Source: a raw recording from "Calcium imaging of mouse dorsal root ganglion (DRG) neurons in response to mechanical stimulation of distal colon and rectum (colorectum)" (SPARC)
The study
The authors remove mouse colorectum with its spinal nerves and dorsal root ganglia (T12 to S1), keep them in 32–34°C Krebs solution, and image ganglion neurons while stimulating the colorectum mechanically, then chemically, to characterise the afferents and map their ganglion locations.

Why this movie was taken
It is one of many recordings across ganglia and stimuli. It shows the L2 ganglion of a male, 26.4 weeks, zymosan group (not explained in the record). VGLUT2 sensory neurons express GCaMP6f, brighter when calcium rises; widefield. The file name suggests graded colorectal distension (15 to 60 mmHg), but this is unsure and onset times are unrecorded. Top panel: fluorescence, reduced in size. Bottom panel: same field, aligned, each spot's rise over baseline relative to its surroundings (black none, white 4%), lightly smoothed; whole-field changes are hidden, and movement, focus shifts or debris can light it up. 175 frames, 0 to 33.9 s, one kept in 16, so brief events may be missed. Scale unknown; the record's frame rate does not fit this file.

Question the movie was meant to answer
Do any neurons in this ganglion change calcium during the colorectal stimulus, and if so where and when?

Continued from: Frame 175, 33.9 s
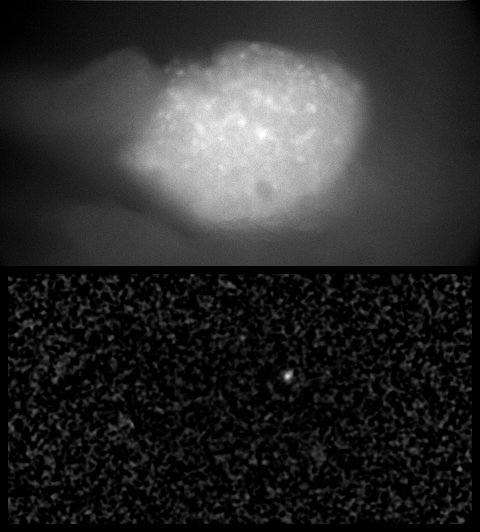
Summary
Spikes from peripheral endings can invade sensory somata in the ganglion, where calcium entry brightens GCaMP6f; pumps and internal stores then clear it. Most of this ganglion stayed quiet. A central and a far-side neuron were raised at 0.0 s and fell from about 2 and 3.2 s. Both rose again from about 9 s, joined by the far-side cell's inner neighbour, and declined at different times from about 12 s. This pair was active again, weakly at 17 s and with a stronger outer-cell peak at 20.3 s. The neuron nearer the dark spot had three episodes: a weak one from 11.1 s, a peak at 16.4 s, and a climb from 20.5 s to about 10% over its surroundings near 27.5 s, clearing by 32 s. The upper-middle neuron rose from 16.8 to 18.9 s and faded slowly. The site below the pair, probably two overlapping somata, first lit at 12.1–12.6 s and ended strongly active.

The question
The movie answers this largely. Yes, six or seven neurons in the central and upper ganglion probably change calcium, most clearly at 0.0, 11.9, 18.9, 27.5 and 33 s. They are compact and return to fixed positions while movement signals come and go. Onset times are unrecorded, but the whole ganglion is displaced in steps, about 12.6–17.2, 18.9–23.7 and 25.3–30.3 s. This pattern suits 5-second pressure steps, the protocol used in similar work [PMC6513768], and in a distension recording of the same mouse's L6 ganglion a neuron switches on for 5 seconds at close to the same times. No L2 neuron follows these steps. The far-side cell peaks early in the second but is silent in the third; the neuron nearer the dark spot climbs through a release and falls during a hold. So time-locked colorectal responses are not evident; ongoing firing or other nerve input is likelier. The step timing is inferred, so weak or delayed responses are not excluded.

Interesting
First, the central and outer far-side neurons were active together twice, at 0–5 s and from 9 s, and the first time precedes any visible step. They may share a rhythmic input, such as gut contraction, or fire spontaneously after inflammation. I am fairly sure of the recurrence, unsure of the cause. Record colorectal pressure simultaneously, then cut the lumbar splanchnic nerve.

Second, the neuron nearer the dark spot built calcium for seven seconds. In a mucosal-shear recording of this ganglion a neuron at the same place also rose, from about 9.7 s, and faded over more than ten seconds. It could respond to both stimuli, but muscular/mucosal afferents are described for the pelvic pathway only [PMC6288476], so recurrent ongoing firing is at least as likely. Image it repeatedly without any stimulus, with electrical recording.

Third, the adjacent pair switched on together but later diverged. Shared input could explain this; so could coupling through satellite glia, which colonic inflammation increases [PMC4602093]. I have low confidence in coupling. Stimulate one cell alone, with and without a gap-junction blocker, comparing zymosan and control mice.

